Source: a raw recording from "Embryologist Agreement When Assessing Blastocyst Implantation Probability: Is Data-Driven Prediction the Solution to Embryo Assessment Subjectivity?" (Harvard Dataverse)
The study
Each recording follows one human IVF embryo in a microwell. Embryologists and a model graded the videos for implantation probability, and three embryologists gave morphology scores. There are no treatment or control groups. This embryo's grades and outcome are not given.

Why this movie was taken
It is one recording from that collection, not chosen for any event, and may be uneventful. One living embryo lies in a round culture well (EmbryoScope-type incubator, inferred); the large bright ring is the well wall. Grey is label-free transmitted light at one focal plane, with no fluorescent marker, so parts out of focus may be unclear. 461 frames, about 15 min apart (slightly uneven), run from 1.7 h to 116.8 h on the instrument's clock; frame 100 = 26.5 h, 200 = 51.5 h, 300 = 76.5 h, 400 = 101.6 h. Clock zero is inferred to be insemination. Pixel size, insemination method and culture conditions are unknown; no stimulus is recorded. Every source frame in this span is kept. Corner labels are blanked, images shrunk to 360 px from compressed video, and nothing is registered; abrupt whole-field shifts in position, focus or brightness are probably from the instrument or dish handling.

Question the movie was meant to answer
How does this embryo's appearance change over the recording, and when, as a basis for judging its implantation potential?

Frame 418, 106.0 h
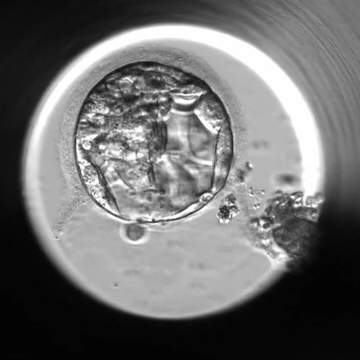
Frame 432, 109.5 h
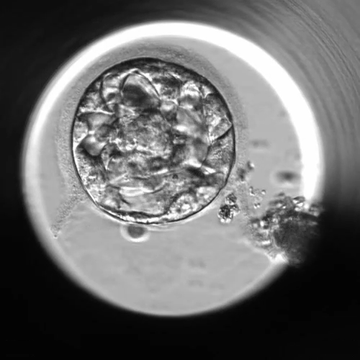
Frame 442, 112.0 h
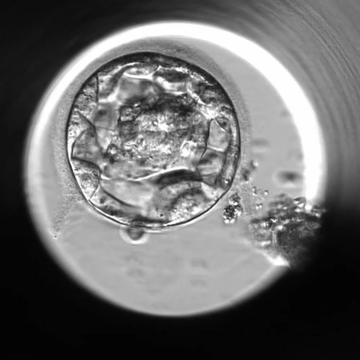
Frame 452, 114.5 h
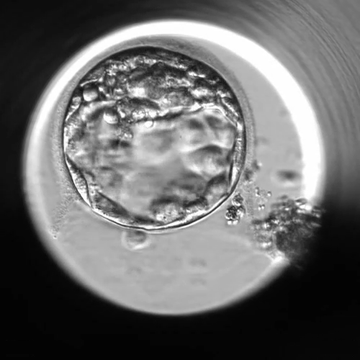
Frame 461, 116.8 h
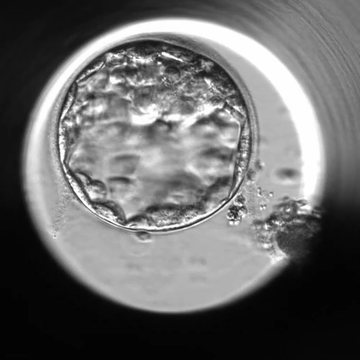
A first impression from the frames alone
The inner clump is repeatedly stretched by taut connections and recoils, possibly through cytoplasmic strings. Seen (frames and notes): the clump tightens at 106.5-108.3 h. It is joined to the lower wall by a thin taut edge through 112.8 h and is a ball without that edge at 113.3 h. It becomes a band by 114.5 h, trails a tip with tiny bodies at 114.8 h, reaches the neighbouring wall at 115.3 h and is a smooth lens by 116.0 h. Overall width keeps increasing. Established: cytoplasmic strings crossing the cavity between inner cell mass and mural trophectoderm are known in expanding human blastocysts. Inference: the taut edge and trailing tip may be such strings or broader cell bridges that load as the cavity grows and then detach, making the clump a natural recoil experiment. Focus change or tilt could mimic release.

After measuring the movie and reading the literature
Inner cell clump separates from blastocyst wall
In one human embryo, the edge of the inner cell clump appeared to come away slowly from the neighbouring wall as the embryo swelled, and the clump rounded up, but the single-plane pictures do not show a taut string snapping or a repeated recoil.

The tests this claim needs most, neighbouring focal planes and a measure of force, cannot be run on this recording. What follows is one event in one of four movies.

As a human blastocyst fills with fluid, the inner clump that will form the embryo proper must come away from all but one side of the outer wall. The first reader proposed that taut connections, perhaps cytoplasmic strings, repeatedly stretch the clump and let go.

One separation is visible. Around 112 h the clump's lower border is a straight bright edge meeting the left wall at a cell junction. Over frames 443-446 the corner moves off that junction, the gap growing from about 1-2 to 14 px by eye, and by 447 the clump is a ball. Its frame-to-frame correlation falls to 0.48 and 0.41 while three wall regions stay at 0.72-0.81 and the surroundings do not shift. Fitted radius keeps rising. In-plane rotation, stage shift and general refocus do not explain this.

Several measurements weaken it. Nine of 45 intervals have a clump correlation as low, so the drop is not unique. Edge strength halves at 447, but in a fixed box that the clump had left. In ISLI_394 a string fades and is visible again within a few frames, so vanishing from one plane is not detachment. The widening gap, seen in focus, is the stronger evidence.

'Repeatedly' fails. The tightening at 106.5-108.3 h is gradual, and the later band, tip and lens have no definable release. At 430>431 clump and walls change together (0.21-0.45): a reorientation or partial collapse of the whole embryo. No separate thin strand is visible at the site, and 15-min sampling could not record elastic recoil.

In one of three other movies, ISLI_394, a thick bridge thins to a string during expansion and is not seen when the blastocyst collapses, although a faint line later may mean it survived. EQWJ_737 shows no bridge in sampled frames; SIXD_1192 is ambiguous. None repeats the separation without collapse.

The nearest paper opened, PMC10366360, reports strings in 169 of 208 human blastocysts and proposes that blastulation elongates early contacts. PMC9366165 finds similar frequency. Closer papers could not be read. The best account is ordinary: a leftover broad contact came apart during expansion and the clump rounded. Cause and tension are inferred; active rounding or movement in depth remain open. All that is left as new is the time course of one apparent release.

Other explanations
1. Clump movement in depth, rolling or tilt taking the contact out of focus. For: one plane only; the ISLI_394 string fades at 409-412 and is visible at 413-415. Against: wall regions keep 0.72-0.81 at 446-448, and the gap widens in focus over 443-446. About 22% for 443-448. For 430>431 a whole-embryo change leads (about 85%); reorientation and partial collapse cannot be separated.
2. Active rounding of the clump, cells letting go without load from the cavity: fits gap and ball equally; no force measured. About 15%.
3. Taut thin string that snaps and recoils: no isolated thin strand at the site in frames 442-449, and the gap grows over at least three frames. A recoil within 15 min would be missed. About 4%.
4. Instrument shift, focus step or splice: outside drift and debris sharpness are steady. About 1%.

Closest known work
Nearest opened: PMC10366360 (passages). Human time-lapse; 169 of 208 blastocysts (81.2%) had strings between inner cell mass and mural trophectoderm, 24.3% of them thick, seen during blastocyst formation and at full blastocyst; authors propose early formation, then elongation by blastulation. Same: stage, clump-to-wall connection, elongation during cavity growth. Left as new: only the time course of one apparent separation without collapse, followed by rounding; not described in the passages read.
PMC9366165 (passages opened): strings in 79.08% of 1,267 cycles, with better outcome; cites filopodia extending and retracting and a possible origin in polar-to-mural cell migration. No release dynamics in the passages read.
Ebner 2020 (not open; title and citing text): links strings to spontaneous collapse; possibly covers the ISLI_394 pattern. Eastick 2021, PMC8417169 (tried, not available) and Eastick 2022: not read. Any of these could already describe detachment.
PMC6912163 (abstract opening only): mouse lumen expansion and lineage sorting.

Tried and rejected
Polar rotation search: best at 0.5 deg or less or no gain at 446>447, so rigid in-plane rotation rejected. Texture segmentation saturated the search disc before frame 447 and picked up wall texture later; discarded. Automatic lower-margin tracing gave no or conflicting values; discarded. Kymographs show the break near 431 but are too cluttered to time the separation. Positive control: the correlation test detects the visible change at 430>431 in all five regions. Calling the ISLI_394 strand the same event as the main one: rejected, since that is a thin string and a collapse follows. Raw-data handling: single-plane imaging could produce an apparent detachment; compression and shrinking to 360 px could hide a thin strand but would not move the clump and not the walls; no averaging or frame skipping was applied to the main movie (background).

